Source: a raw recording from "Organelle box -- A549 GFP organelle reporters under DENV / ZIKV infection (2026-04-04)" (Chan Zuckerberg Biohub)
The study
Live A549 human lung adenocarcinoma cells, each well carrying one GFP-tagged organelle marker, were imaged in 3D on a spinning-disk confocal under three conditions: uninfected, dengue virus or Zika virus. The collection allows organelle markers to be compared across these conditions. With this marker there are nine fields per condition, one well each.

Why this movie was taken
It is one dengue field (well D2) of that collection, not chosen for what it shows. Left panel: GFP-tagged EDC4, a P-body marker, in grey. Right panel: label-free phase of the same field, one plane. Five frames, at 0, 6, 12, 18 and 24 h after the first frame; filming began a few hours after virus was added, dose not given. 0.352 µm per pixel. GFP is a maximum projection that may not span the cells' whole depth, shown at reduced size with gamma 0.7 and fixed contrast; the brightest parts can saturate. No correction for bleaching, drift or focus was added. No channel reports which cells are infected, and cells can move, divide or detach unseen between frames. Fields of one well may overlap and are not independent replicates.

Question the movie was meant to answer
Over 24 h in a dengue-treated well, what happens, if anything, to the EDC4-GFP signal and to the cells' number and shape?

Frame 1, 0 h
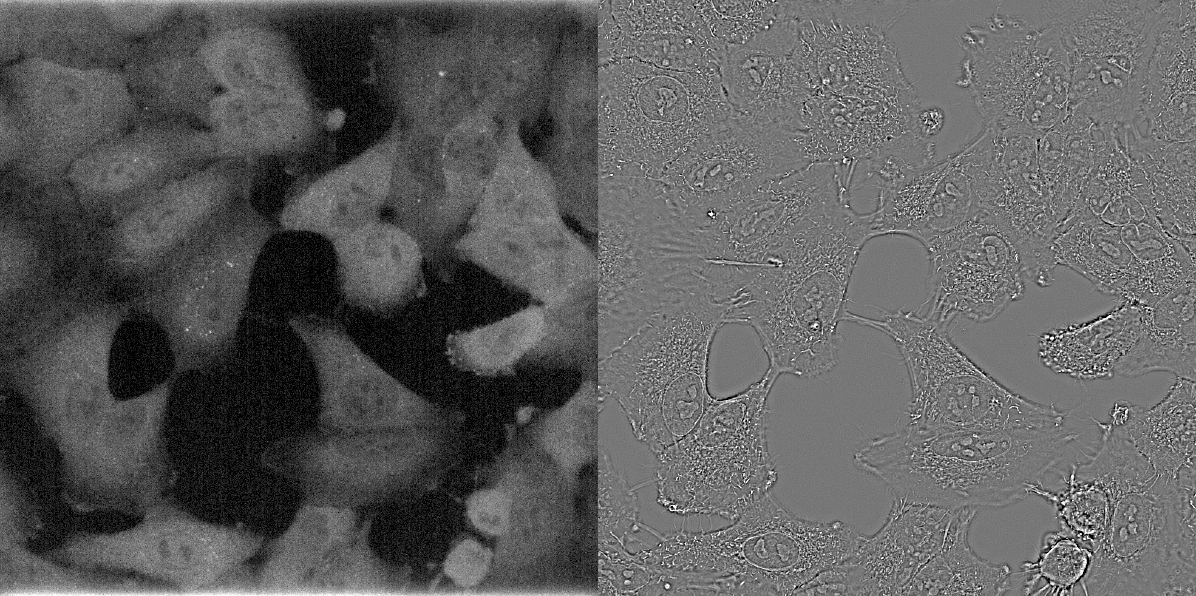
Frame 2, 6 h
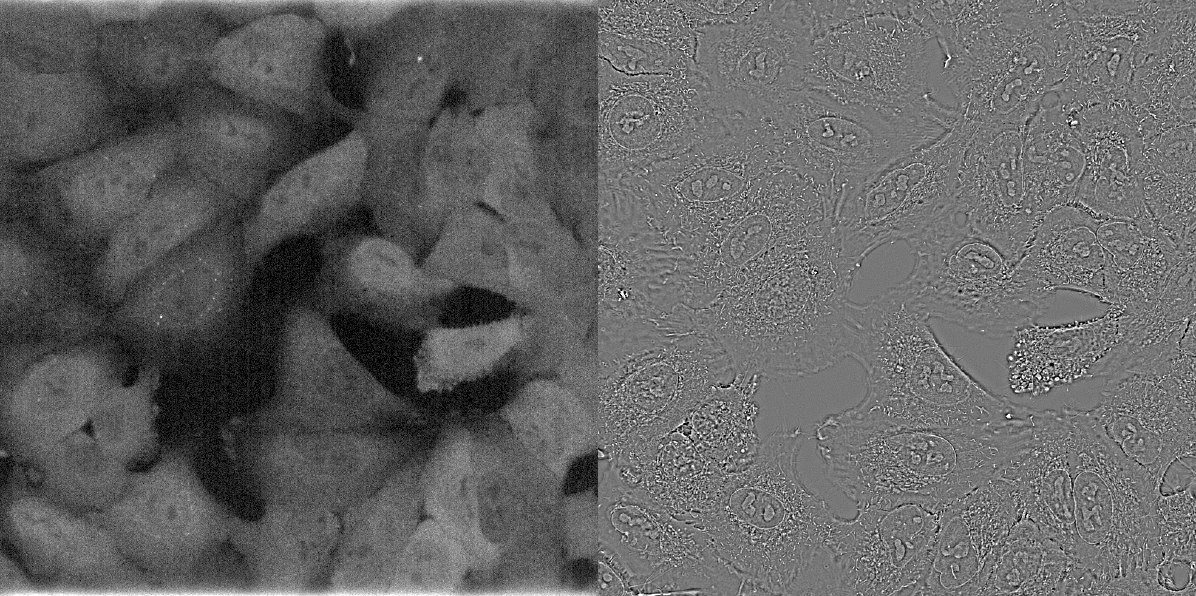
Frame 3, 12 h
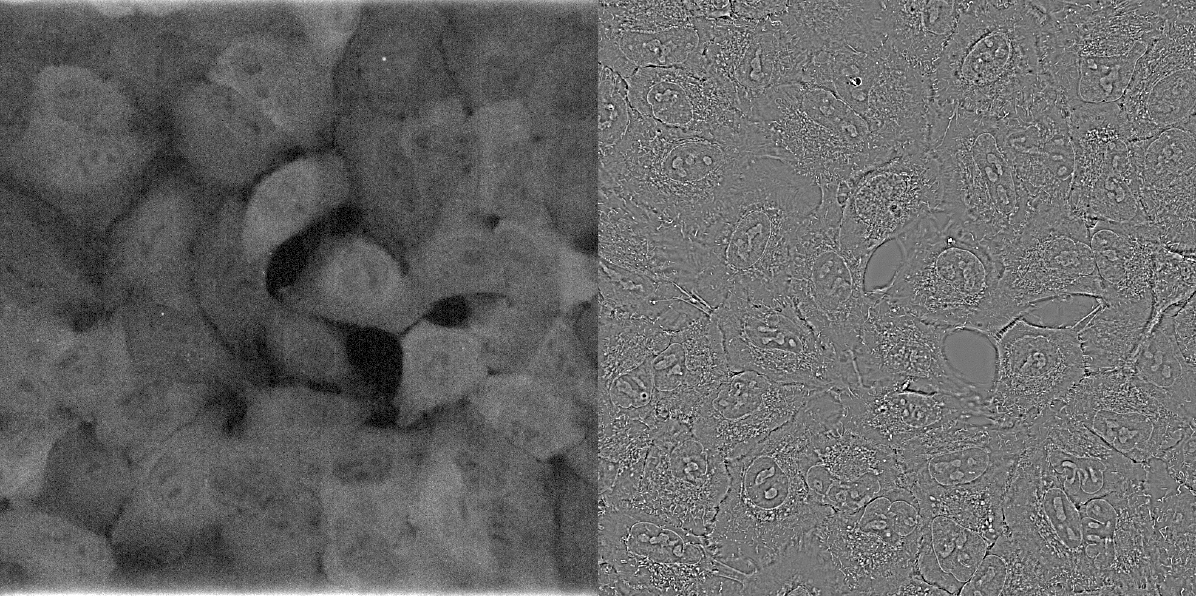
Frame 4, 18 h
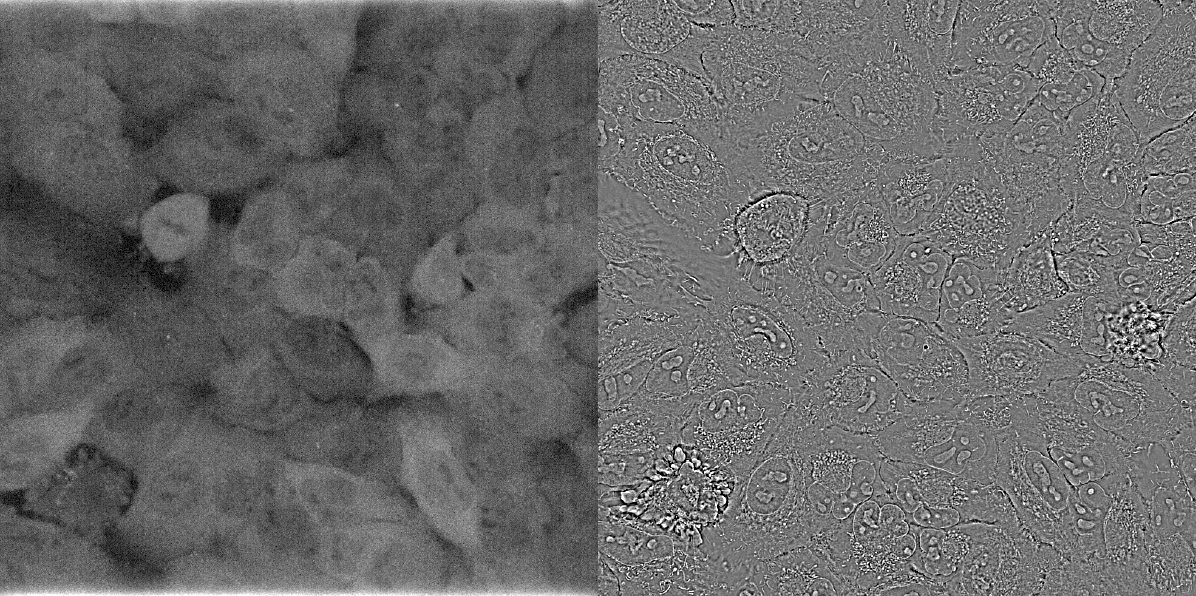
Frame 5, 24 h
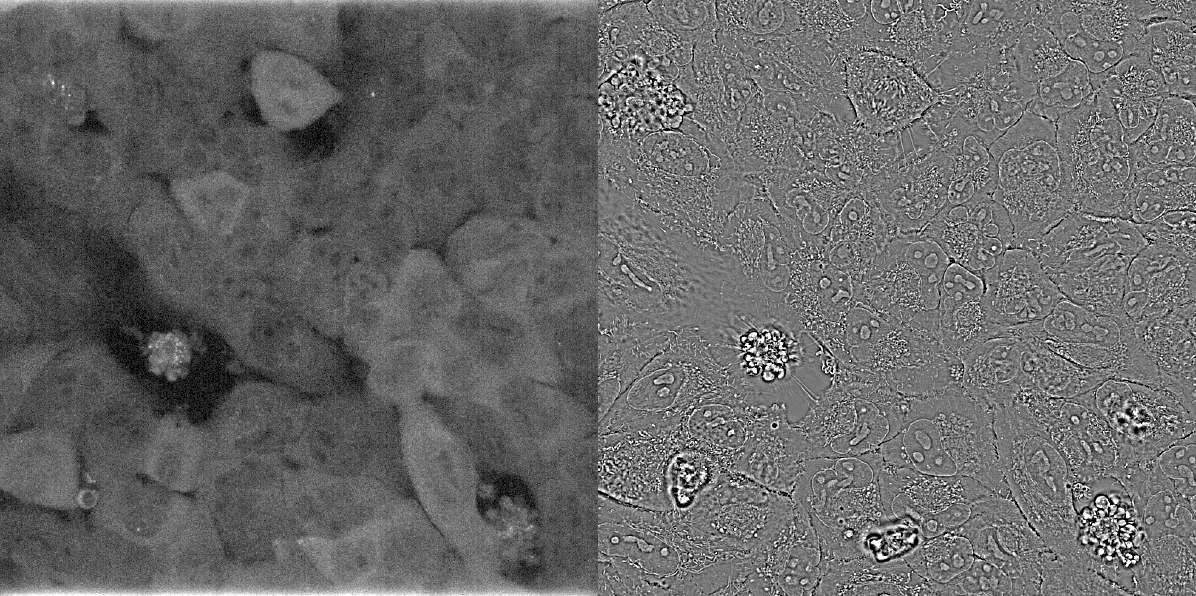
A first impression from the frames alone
Nuclei become lobed or horseshoe-shaped around a compact granular cluster while EDC4-GFP does not collect there. Seen: most nuclei are oval at 0 h. A few are notched at 12 h, and many wrap around a dense granular cluster at 18 and 24 h. The EDC4-GFP haze shows no obvious focus or hole at the clusters. Known: flaviviruses build juxtanuclear membrane compartments. Centrosomal organelle packing and crowding also indent nuclei. Inference: if these are replication compartments, bulk EDC4 is neither strongly recruited to nor strongly excluded from them. Neither one phase plane nor a projection can prove this.

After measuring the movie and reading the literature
Dented nuclei in one dengue-well field
In one dengue-treated field 15 of 37 scored nuclei were horseshoe-shaped or lobed around a granular patch after 24 hours, but about one in ten untreated nuclei looked the same, a second field of the same dengue well was no different from untreated fields, and the tagged protein EDC4 was neither strongly gathered in the patches nor strongly missing from them.

Two results speak against a dengue effect and come first. A second field of the same dengue well had 6 of 40 lobed nuclei at 24 h, no different from 8 of 71 in two uninfected fields (p=0.57), and a Zika field had 2 of 18. No test here can say which cells are infected or what the clusters are.

The first reader's observation itself holds. Most nuclei that can be outlined at 0 h are oval, though one is already folded. By 18 and 24 h many flat, attached cells carry nuclei that are kidney-shaped, horseshoe-shaped or lobed, with a granular area filling the hollow. The rim is sharp and follows the hollow, so noise, focus or the blebbing death seen nearby do not explain it, although a single plane cannot show how deep the hollows are.

I scored shuffled, turned quarter-fields by eye, imperfectly blind. The main field had 15 of 37 lobed nuclei at 24 h against 8 of 71 uninfected (p=0.0009), with similar numbers of scorable nuclei per field. Eight of the 15 lie in one quadrant; without it the contrast is 7 of 25 against 8 of 71 (p=0.06). All virus fields pooled give 23 of 95 (p=0.04), but without the main field 8 of 58. Nuclei are not independent and there is one well per condition. The excess belongs to this field, not to dengue.

The baseline, about one in ten without virus, is probably organelles and filaments packing beside the nucleus. In A549 cells perinuclear vimentin drives lobed nuclei without any virus. Crowding is plausible, but local density was not measured and the rise in uninfected fields is not significant (p=0.10). A virus contribution to the local excess remains possible: Zika and West Nile viruses gather replication membranes on one side of the nucleus in A549 cells, and dengue compacts vimentin near the nucleus in another line. I put it at about 40%. I found no paper measuring nuclear indentation in dengue-infected cells, but read most papers by passages only.

EDC4-GFP at 15 hand-picked clusters matched surroundings (1.007; random places 1.004; p=0.63), while 12 nucleoli gave a clear dip (0.86, p=0.001). In ten pairs, clusters were slightly brighter than nuclear lobes (1.10, p=0.04) and not different from cytoplasm (1.09, p=0.28). Uninfected granule patches gave 1.09. So strong recruitment or exclusion was not seen, but a maximum projection can fill a hole or dilute a focus, and nothing shows that these clusters are viral.

The record reports nothing on nuclear shape. Deciding test: score the archive's virtual nuclei in all 27 fields against local density, then stain matched wells for double-stranded RNA, vimentin and a centrosome marker.

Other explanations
1. Crowding alone (about 30%). For: gaps close in every in-focus movie (main smooth area 0.133 to 0.000); uninfected 2/70 at 0 and 12 h against 8/71 at 24 h, p=0.10, a rise that is not significant. Against: scorable nuclei at 24 h are 37, 40, 38 and 33 in the main, DENV_3 and two uninfected fields, yet 41% against 9-15% are lobed. Local density per cell was not measured. 
2. Local clone or inherited nuclear shape (about 20%). For: 8 of 15 in one quadrant; A549 nuclei can become lobed through vimentin without virus. Against: other quadrants 25-30%, though not significantly above uninfected (p=0.06). 
3. Scorer bias from incomplete blinding (about 10% as the main cause). Cannot explain the plain horseshoes of the upper right quadrant. 
4. Early apoptosis: unlikely, because the cells are flat with clear nucleoli and some persist from 18 to 24 h. 
5. Projection, single plane or excerpt. Phase is a single plane, so a nucleus lying over or under granules can look indented and the depth of hollows is unknown; focal plane changes which nuclei can be scored (uninfected_0 is the proof). Sharp rims following the hollow make a pure artefact unlikely. For GFP, a maximum projection can fill a hole or dilute a focus, so absence of contrast may be produced by projection. Five frames, 6 h apart, hide divisions and movement.

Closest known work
Nearest, virus: PMC13288479 (opened, passages): West Nile and Zika replication vesicles gather on one side of the nucleus at the centrosome, caged by vimentin, in A549 cells. Same: cell line, one-sided compact mass. Different: fixed and stained, not dengue, no nuclear shape measurement in the passages read. 
Nearest, shape: PMC11647624 (opened, passages): without virus, perinuclear vimentin lies at the concave side of crumpled or lobulated nuclei; in A549 cells TGF-beta induces this and vimentin loss largely prevents it. Same: cell line and nuclear shape. Different: no virus. 
PMC10754076 (opened): live ER imaging in Zika infection; ER clusters merge into a perinuclear compartment of 50-300 square micrometres; no match for indentation terms. 
PMC12968617 (opened): dengue-2 compacts vimentin next to the nucleus in U2OS cells; no nuclear shape passage found. 
PMC10766649 (opened), PMC9640912 (opened): no nuclear shape result in passages read. PMC13517270 (opened): no match for the terms. 
EDC4 in flavivirus infection: searches 13 and 32 found no direct report. 
Left as new: only a label-free, single-field count of lobed nuclei in a dengue well, and a weak-power EDC4 negative at unidentified clusters.

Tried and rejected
Automatic nuclear solidity from phase was not attempted: outlines are thin and broken by granules. uninfected_0 was dropped for focus. GFP spot counts show no condition pattern: 25, 10, 49, 56 and 6 at 24 h in main, DENV_3, ZIKV_5, uninfected_8 and uninfected_2, so no P-body claim is made. Twelve patches were never seen: six at 0 h other than the extra listed below and the rest at 12 h, plus one ZIKV_5 patch at 24 h; three of the main movie's four 0 h patches are among them. Checks showed no pictures. Dengue as a well-wide cause was rejected on DENV_3.

